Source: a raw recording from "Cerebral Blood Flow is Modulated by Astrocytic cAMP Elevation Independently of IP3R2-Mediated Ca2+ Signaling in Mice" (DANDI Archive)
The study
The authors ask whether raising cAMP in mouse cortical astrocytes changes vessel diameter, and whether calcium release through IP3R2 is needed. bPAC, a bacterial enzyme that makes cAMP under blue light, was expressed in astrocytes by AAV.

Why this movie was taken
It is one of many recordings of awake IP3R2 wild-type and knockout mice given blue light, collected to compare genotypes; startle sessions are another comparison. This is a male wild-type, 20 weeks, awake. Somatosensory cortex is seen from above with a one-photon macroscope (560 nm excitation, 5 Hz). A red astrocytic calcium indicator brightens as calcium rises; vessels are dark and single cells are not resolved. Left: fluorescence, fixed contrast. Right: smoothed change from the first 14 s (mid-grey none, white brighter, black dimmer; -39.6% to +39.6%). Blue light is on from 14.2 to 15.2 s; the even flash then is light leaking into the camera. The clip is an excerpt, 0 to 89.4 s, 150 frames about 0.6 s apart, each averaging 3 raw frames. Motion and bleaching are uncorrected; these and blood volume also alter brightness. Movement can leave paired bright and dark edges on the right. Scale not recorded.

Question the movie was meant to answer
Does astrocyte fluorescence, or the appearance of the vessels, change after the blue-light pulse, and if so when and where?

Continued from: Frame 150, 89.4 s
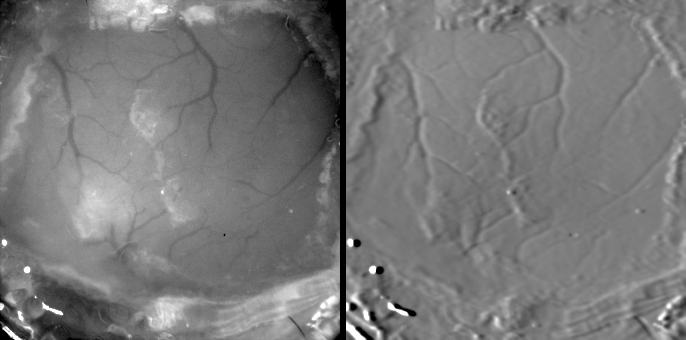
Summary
Astrocytes link neurons to vessels through their endfeet. Noradrenaline and other Gq signals can open IP3R2 and release stored calcium; bPAC instead makes cAMP, whose effect on calcium is being tested. Single cells merge here, so brightness is a population signal.

Before the pulse the cortex rose by about 5% after a movement at 1.2 to 1.8 s, and was rising again after the 12.6 s movement when the light came on. The flash at 14.4 s masks any immediate response. The cortex then kept brightening after the light ended, peaking near 31% at 16.2 s, probably a large calcium rise. It fell to about 13% by 21.6 s, with a pause near 19 s, as pumps presumably cleared the cytosol.

Further rises of about 8, 8 and 5 percentage points followed movements at 24.0, 31.8 and 57.0 s, probably arousal-driven release. A 3-point rise near 40 s came without movement. Movements at 68.4, 77.4 and 86.4 s were followed by changes of only 1 to 3% in most of the cortex, too small to separate from blood volume or head position. The astrocytes ended near rest, without a sustained plateau.

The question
Astrocyte fluorescence does change: beyond the flash, it rises across the cortex, peaks near 16.2 s, and is still 18% raised at 18.6 s, most strongly around the lower bright patch. Tissue outside the cortex had largely fallen back by 15.6 s, so light leak alone cannot explain it. In other recordings of the set with almost still heads, fluorescence also grew for one to two seconds after the pulse, to about 5 to 10% in three wild-type recordings and about 4% in one knockout. A preceding movement is therefore not needed for a rise after the pulse, but may have enlarged this one. Whether cAMP or a light-induced startle drove it cannot be decided from this recording. The knockout's small rise shows that not all of the signal requires IP3R2; indicator photoactivation or other calcium sources could contribute.

The surface vessels do not measurably widen or narrow: three main branches stay within about 3% of their starting width whenever the head is settled. Their darkness against the tissue does change. It climbs to about a fifth above baseline at 18.6 s, two seconds after the calcium peak, is still about 13% up at 22.8 s, and is near baseline after 60 s. Small or deeper calibre changes could be missed.

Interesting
First, the rise after a movement was about 5% before the light, about 8 points at 25 and 33 s, 5 points at 58 s, and small later. Residual cAMP might modestly prime stores or Gq signalling, but arousal may simply have differed, and in other work astrocyte calcium responses shrank over repeated shocks (PMC6981284). Confidence is moderate for the pattern and low for priming. Repeated, measured startles with and without bPAC, plus adrenergic blockers, would test it.

Second, vessel contrast lagged the first calcium peak and did not climb with the second or third. Missing indicator in blood would have tracked the glow each time, so the vessels may have held or absorbed more blood after the pulse. Blue light alone can dilate arterioles in naive mice (PMC5290324), so bPAC need not be the cause. Confidence is moderate for the lag and low for its cause. Plasma-dye diameter measurements with light-only controls would test it.

Third, this mouse's post-pulse peak was about three to six times those of the three other wild-type recordings checked, including one from the same animal at 14 weeks, and it moved far more. Arousal may have added to the light response. Confidence is low with so few recordings. Pulses given at matched pupil size or during stillness would test it.

